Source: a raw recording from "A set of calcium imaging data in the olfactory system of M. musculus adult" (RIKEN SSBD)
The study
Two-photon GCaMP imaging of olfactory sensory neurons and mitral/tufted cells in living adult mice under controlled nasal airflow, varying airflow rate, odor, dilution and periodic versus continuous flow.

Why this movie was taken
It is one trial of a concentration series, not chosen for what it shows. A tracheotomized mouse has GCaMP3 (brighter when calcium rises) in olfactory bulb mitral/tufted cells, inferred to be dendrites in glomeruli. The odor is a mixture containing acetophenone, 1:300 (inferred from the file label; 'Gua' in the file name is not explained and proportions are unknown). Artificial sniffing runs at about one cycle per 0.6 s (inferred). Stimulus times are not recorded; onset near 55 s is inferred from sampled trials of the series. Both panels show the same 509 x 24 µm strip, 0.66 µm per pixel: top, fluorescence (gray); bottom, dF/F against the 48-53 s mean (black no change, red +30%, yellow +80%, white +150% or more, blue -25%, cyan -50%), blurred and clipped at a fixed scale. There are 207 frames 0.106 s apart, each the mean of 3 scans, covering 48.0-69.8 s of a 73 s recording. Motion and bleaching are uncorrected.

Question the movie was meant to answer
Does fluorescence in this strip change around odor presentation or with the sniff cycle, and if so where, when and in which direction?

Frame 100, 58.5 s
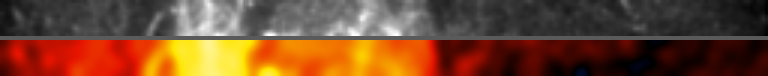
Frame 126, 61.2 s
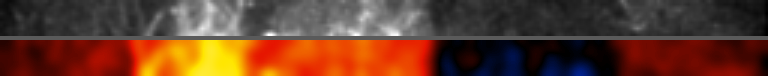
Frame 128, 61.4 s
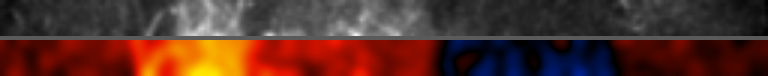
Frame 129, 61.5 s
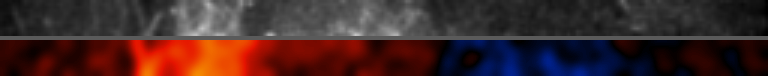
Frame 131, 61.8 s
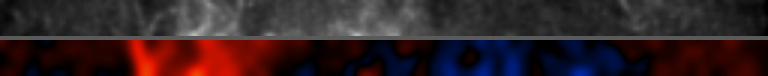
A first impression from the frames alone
The strongest responder falls silent during the odor and still lacks a clear airflow rhythm at the end of the movie. Seen: dendrites here stay near the display limit to 56.2 s, then drop to about +10% by 58.5 s and to baseline or below by 61.2 s, while the patch and its neighbor keep firing with each sniff. The sniff rhythm this territory had before odor is lost and has only partly reappeared by 69.8 s, when it is still about 8% down. Known: in other work, the mechanical and odor responses of olfactory sensory neurons share a cAMP transduction cascade. Inference: if those neurons adapt deeply, odor drive and airflow drive should disappear together and return slowly, as here. Depolarization block alone would have to outlast the low-calcium phase. Persistent inhibition remains possible.

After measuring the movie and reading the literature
Odor erases the airflow rhythm in driven glomeruli
In one mouse's olfactory bulb, the patch that responds first and most strongly to a strong odor stops responding and loses its pulse with each artificial sniff while the odor still seems to be on; two other odor-driven patches lose that pulse only when their odor response ends, and one undriven patch keeps it.

Stated first: the cause is untested. Sensory terminals, drugs, airflow-only trials and repeats of each dose are missing, and the one dose test I could run came out against a graded effect.

Seen: before odor, four territories pulse with each 0.6 s artificial sniff by about 10%, D and E in one phase, B and C nearly opposite. On odor, D responds first and most strongly (+290%), then collapses while B and C keep pulsing: +10% in displayed dF/F at 58.5 s, baseline by about 61 s. Its rhythm falls from 9.8% to 0.0% at 60-61.5 s, is about 0.5% until 65.5 s, and reaches 3.3% at the end. An injected 2% rhythm is recovered and total fluctuation falls from 7.6% to 1.4%, so the silence is real. Registration and sub-regions show no artefact. The observation holds, except that a weak rhythm is back from about 67 s. Loss during odor is 1 of 3 excited territories here and 0 of 3 at 1:2700.

The reader missed that B and C lose their rhythm too once their odor response ends. Over both movies the rhythm at 62 s is 4-38% of its size before odor in 6 of 6 excited territory-trials, and 86-112% in 2 of 2 for E, the single testable non-excited territory. That is four territories in one mouse. A is excited but pulses too weakly to test. E was not wholly untouched: it fell to 5.7% during the 1:2700 odor.

Against a simple reading: among excited territories odor strength does not predict the rhythm left (rho -0.2, p 0.70); C recovers faster at the weaker dose but B does not, and D ends worse. At 1:2700 D's rhythm returns to about 8% and is then lost again as its mean drops to -27%. Rhythm size also tracks mean level (rho 0.85), so a low-calcium floor may contribute, although D is silent at a mean of -3% at 60-62 s.

Adaptation or silencing of sensory neurons is the best single explanation (about 45%), with silencing of OMP-poor sensory neurons as the nearest precedent and peripheral habituation as support. Inhibition or after-suppression in the driven glomerulus is close behind (about 38%). M/T depolarization block is unlikely. The interpretation cannot be decided here.

The source text was unreachable and its concentration-series figure may show this. New, if it does not: glomerulus-specific loss of the airflow rhythm after odor in M/T dendrites.

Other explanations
1. Inhibition or intrinsic after-suppression in the driven glomerulus or its mitral/tufted cells (about 38%). For: undershoot in B, C and D; second suppression of D at 1:2700; later trough in D (65-67 s) than B or C (62.5-65 s) in the main movie; M/T suppression persists after GABA-B block and is removed by APV+NBQX. Against: must silence D for seconds during odor with no fall below baseline, and spare E.
2. Indicator nonlinearity or low-calcium floor (about 7% alone, likely contributor). For: over territories and times, rhythm size tracks mean level (rho 0.85, pooled and not independent). Lost pulses would themselves lower the mean, so direction is open. Against: D at 60-62 s has 4% of its rhythm at a mean of -3%; at similar means (-16 to -17%) D has 0.5% here but 5.3% at 1:2700.
3. Depolarization block of M/T dendrites (about 5%). Against: calcium is at or below baseline in the silence; B, strongly driven, keeps firing.
4. Motion, focus, bleaching, display, averaging, or a change in odor delivery (about 5%). Registration, sub-regions and E argue against the first five. Stimulus records do not exist; odor delivery cannot be checked. A global stop of airflow is excluded by E. E itself was not wholly untouched: at 1:2700 it fell to 5.7% during odor and its mean by 13%.

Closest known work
Nearest, opened: PMC7198493. Sensory neurons lacking or low in OMP are silenced by repeated mechanical or odor stimulation, recovering over seconds. Same: mechanical and odor responses both lost after strong drive. Differs: sensory neurons recorded directly, mutants needed; no odor-driven glomerulus losing a sniff rhythm. Left as new: the territory-specific loss of the airflow rhythm after odor in living M/T dendrites, if the unreachable source does not report it.
PMC4585128 (opened): 30 s odor lowers later glomerular odor responses for minutes, through the periphery. Airflow rhythm not tested.
PMC5719977 (opened): mitral cells adapt to about half of peak by 15 s. D falls to baseline in about 5 s; rhythm not followed in passages read.
PMC7378796 (opened): sniff-locked calcium in sensory and M/T cells; no loss after odor in passages read.
PMC8578712 (opened): adaptation and suppression under artificial inhalation with drug tests; clean-air rhythm after odor not followed in passages read.
PMC4672005 (opened): M/T adaptation resembles a lower concentration; no airflow rhythm.
PMC6597857, PMC3027679, PMC13116878 (opened): clean-air or basal activity; no match in passages read.

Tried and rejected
Clipping, duplicate frames, lateral motion, changed structure, patchy loss. Global airflow stop (E). Low fluorescence hiding the rhythm (E equally dim; injection test). Rhythm present but out of step (total fluctuation collapses). Graded dose effect across territories: dropped after a check. Comparing absolute fluorescence between movies: dropped, baselines differ by 10-21% for unknown reasons. Averaging: each frame is the mean of 3 scans (0.106 s) against a 0.6 s cycle, too short to abolish the rhythm, and it applies equally to E and to pre-odor D; the excerpt ends at 69.8 s, so full recovery is unseen; the narrow strip shows only part of each glomerulus. A check stopped on a script error for the second movie; a check replaces it.

